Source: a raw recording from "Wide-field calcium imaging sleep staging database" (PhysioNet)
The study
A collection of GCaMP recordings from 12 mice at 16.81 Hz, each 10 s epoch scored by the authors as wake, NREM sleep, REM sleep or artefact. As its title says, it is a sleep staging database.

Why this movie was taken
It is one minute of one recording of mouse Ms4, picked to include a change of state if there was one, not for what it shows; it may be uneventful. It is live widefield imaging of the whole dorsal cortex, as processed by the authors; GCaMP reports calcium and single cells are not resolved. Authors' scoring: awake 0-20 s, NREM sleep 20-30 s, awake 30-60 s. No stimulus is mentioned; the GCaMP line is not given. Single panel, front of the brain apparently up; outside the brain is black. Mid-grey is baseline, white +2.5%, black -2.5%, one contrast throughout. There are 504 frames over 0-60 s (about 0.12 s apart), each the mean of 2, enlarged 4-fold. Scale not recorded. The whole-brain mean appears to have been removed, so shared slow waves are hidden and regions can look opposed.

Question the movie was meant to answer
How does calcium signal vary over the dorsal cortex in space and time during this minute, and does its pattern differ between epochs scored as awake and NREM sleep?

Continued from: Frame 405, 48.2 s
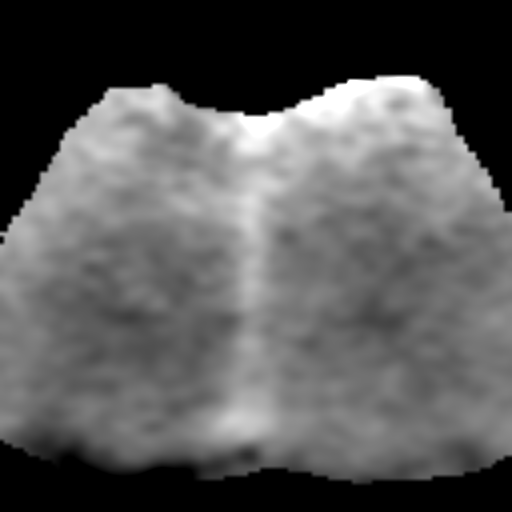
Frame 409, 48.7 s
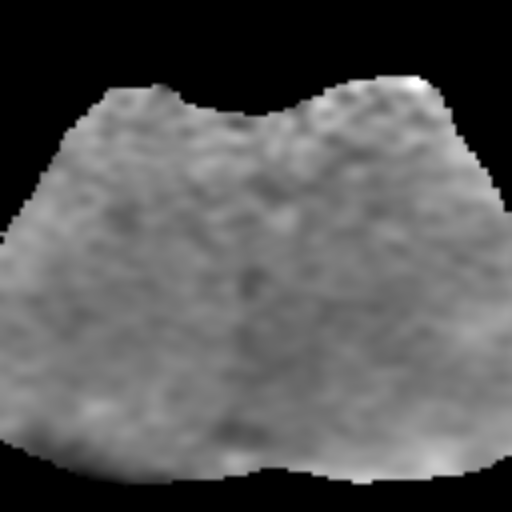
The awake cortex returns toward its shared mean as both its frontal elevation and the mirrored low in middle to posterior cortex, probably somatosensory to parietal, disappear. The low remains at 48.4 s in both hemispheres, about -0.3 to -0.4%, and is roughly halved at 48.5 s; frontal cortex falls over the same quarter second from 0.6-0.9% to about 0.2%. Renewed drive posteriorly and falling drive frontally could do this, but opposite changes this fast, timed with the recovering borders, suggest that movement or blood volume had deepened the pattern.

The pale midline weakens sharply within about 0.12 s, lingers anteriorly at 48.4 s, then gives way to small dark spots. Such quick reversals favour displacement over GCaMP decay or slow venous emptying. The frontal rim flash shrinks to one corner by 48.7 s, while the posterior low shallows and becomes one-sided as the opposite posterior margin brightens. Front-to-back displacement therefore probably gives way to slight tilt again. Faintly raised lateral cortex on that brightening side could be neuronal, but is weak.

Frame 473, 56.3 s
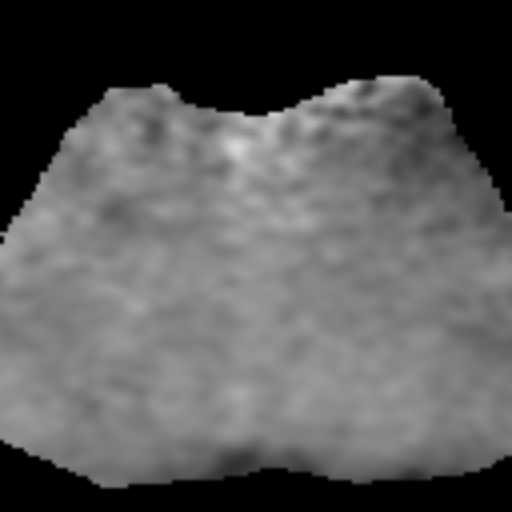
The awake cortex shifts its relative activity from posterior areas to medial frontal and sensorimotor cortex, with brief one-sided lows between. The midline is deeply dark at 48.8-49.1 s and then fades. At 50.0 s two roughly mirrored patches, probably sensorimotor, are low, and by 51.2 s posterior, probably visual to parietal, cortex is broadly high on both sides. Shared thalamic or callosal drive could explain this, but the rim is strongly bright beside the midline, so movement or falling blood volume probably contributes.

The contrast is weaker by 52.5 s. At 53.0 s one hemisphere's posterolateral cortex, probably visual, drops to about -0.9% for a fraction of a second, too briefly to assign securely to falling activity. At 53.8 s medial frontal to parietal cortex is raised, more strongly in the other hemisphere. Lateral sensorimotor cortex then falls to about -0.9% in the first hemisphere at 54.2-54.4 s, beside a posterior rim flash, so movement may contribute; by 55.0 s the rise is mainly anterior. The midline and a thin curved line, probably a pial vein, are dark together at 53.8 s, so venous filling fits better here than at 46.5 s, though displacement could do the same.

By 56.3 s most of the cortex is near the shared mean; one frontolateral margin and the posterior rim are low, probably from movement. These awake samples contain both flat and patterned moments, so neither is specific to a state.

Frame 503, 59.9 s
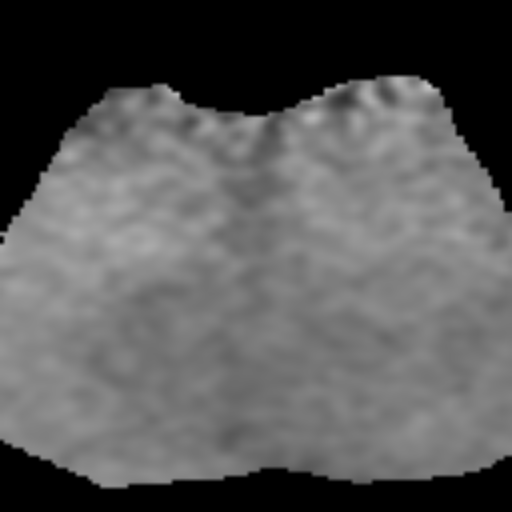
The awake cortex ends the minute by rebuilding two-sided lateral sensorimotor activity, with little frontal involvement. Lateral, probably somatosensory, cortex is first raised mainly in one hemisphere at 56.9 s, beside a deeply low frontolateral margin that suggests movement, and the contrast is weak by 58.1 s. Lateral patches appear on both sides by 59.3 s and reach about 0.45% at 59.5 s. By 59.9 s the rise is broader and stronger in the other hemisphere, with medial and posterior cortex relatively low. Shared thalamic or callosal drive is plausible. The posterior rim is only about 1% low at 59.3-59.5 s and nearer baseline at 59.9 s, so this pattern does not require a deep rim plunge.

The midline darkens along its length by 58.7 s and then partly fades, probably from sinus blood volume or displacement.

Across the minute, the two-sided pattern peaks in awake-scored epochs. Within the NREM-scored one it appears only as a fading, mainly one-sided remnant at 20-21 s and as a beginning at 29-30 s. Arousal could explain that, but one short epoch, with shared waves removed, cannot establish a state difference.

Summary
In the mouse's dorsal cortex, neuronal firing admits calcium and brightens GCaMP, while thalamic and callosal connections probably coordinate areas within and across hemispheres. In this minute, regional activity shifts repeatedly around the shared mean. The clearest recurring pattern is a frontal to sensorimotor rise in both hemispheres, at about 8.2-8.7, 18.8-19.6, 30.3-31.7, 33.0-34.7 and 46.4-47.2 s, with a purely frontal version at 2.9-3.7 s and mainly lateral ones at 43.3 and 59.5 s. Some episodes halve within about half a second, compatible with firing stopping and GCaMP decaying; others fade over one to two seconds, unequally in the two hemispheres.

Other moments favour middle cortex (13-14 s) or posterior, probably visual to parietal, cortex (45.3 and 51.2 s). In the NREM-scored epoch, one hemisphere keeps its sensorimotor elevation until about 21 s, the cortex is nearly uniform around 22.5 s, and a posterolateral rise, probably visual, then reaches about 1.6% at 27.8 s, the strongest local event well inside the margins. The two-sided sensorimotor rise begins at about 29.2-29.9 s, before scoring returns to awake.

The largest changes lie at the rims and midline, notably around 8-9, 15, 18-21, 33-36, 43 and 46-48 s. Displacement and sinus blood volume probably explain these better than firing. Haemodynamic signal could also contribute within the cortex.

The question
The movie partly answers the question. It shows how regional calcium signal varies: broad, often mirrored patterns replace one another over roughly half a second to several seconds.

It does not establish a difference between states. The full two-sided sensorimotor pattern peaked only in awake-scored epochs, and two other recordings of this mouse point the same way without being consistent: it was usually stronger in awake epochs, but was absent in one awake epoch and present weakly in NREM. Regional contrast in the NREM epoch (average spatial spread about 0.30%) lay within the awake range (0.26-0.32%), and regional fluctuations at 0.5-3.5 Hz were about as large as in the quieter awake epochs. Awake cortex was also nearly flat at times (37.6 and 58.1 s). The posterior border was unusually steady from 22 to 33 s, suggesting little movement, but this span runs past the NREM epoch. One 10 s NREM epoch cannot settle the matter, and mean removal hides shared slow waves.

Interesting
1. Sensorimotor rises accompanied posterior-rim plunges near 8, 19, 34, 43 and 46 s, often starting first. Firing linked to movement or arousal could explain this, with the plunge caused by displacement; in other work facial movement accompanied higher calcium in somatosensory and motor cortex (PMC9653484). Confidence is low to moderate: the rise at 30.3-31.7 s had no plunge, the plunge at 15 s had no rise, and lateral cortex opposes the cortex just inside the posterior rim in NREM epochs too, as mean removal tends to produce. Face and body video, pupil and EMG recordings, and frame registration could test it.

2. Posterolateral, probably visual, cortex became active mainly on one side late in the NREM-scored epoch, with the posterior rim steady, and gave way to sensorimotor activity just before the awake scoring. This could be local activation during sleep, part of an awakening, or residual blood-volume signal. Confidence in neuronal activity is moderate, in sleep specificity low. Local field potentials, EEG/EMG, haemodynamic correction and more NREM epochs would separate these.

3. Midline and posterior rim did not always change together: the midline was pale while the rim was low at 48.2 s, and it darkened from 32 s while the rim was steady. Separate displacement and sinus-volume effects are likely, with moderate confidence. Reflectance imaging at haemoglobin-sensitive wavelengths and a calcium-insensitive fluorophore could distinguish them.

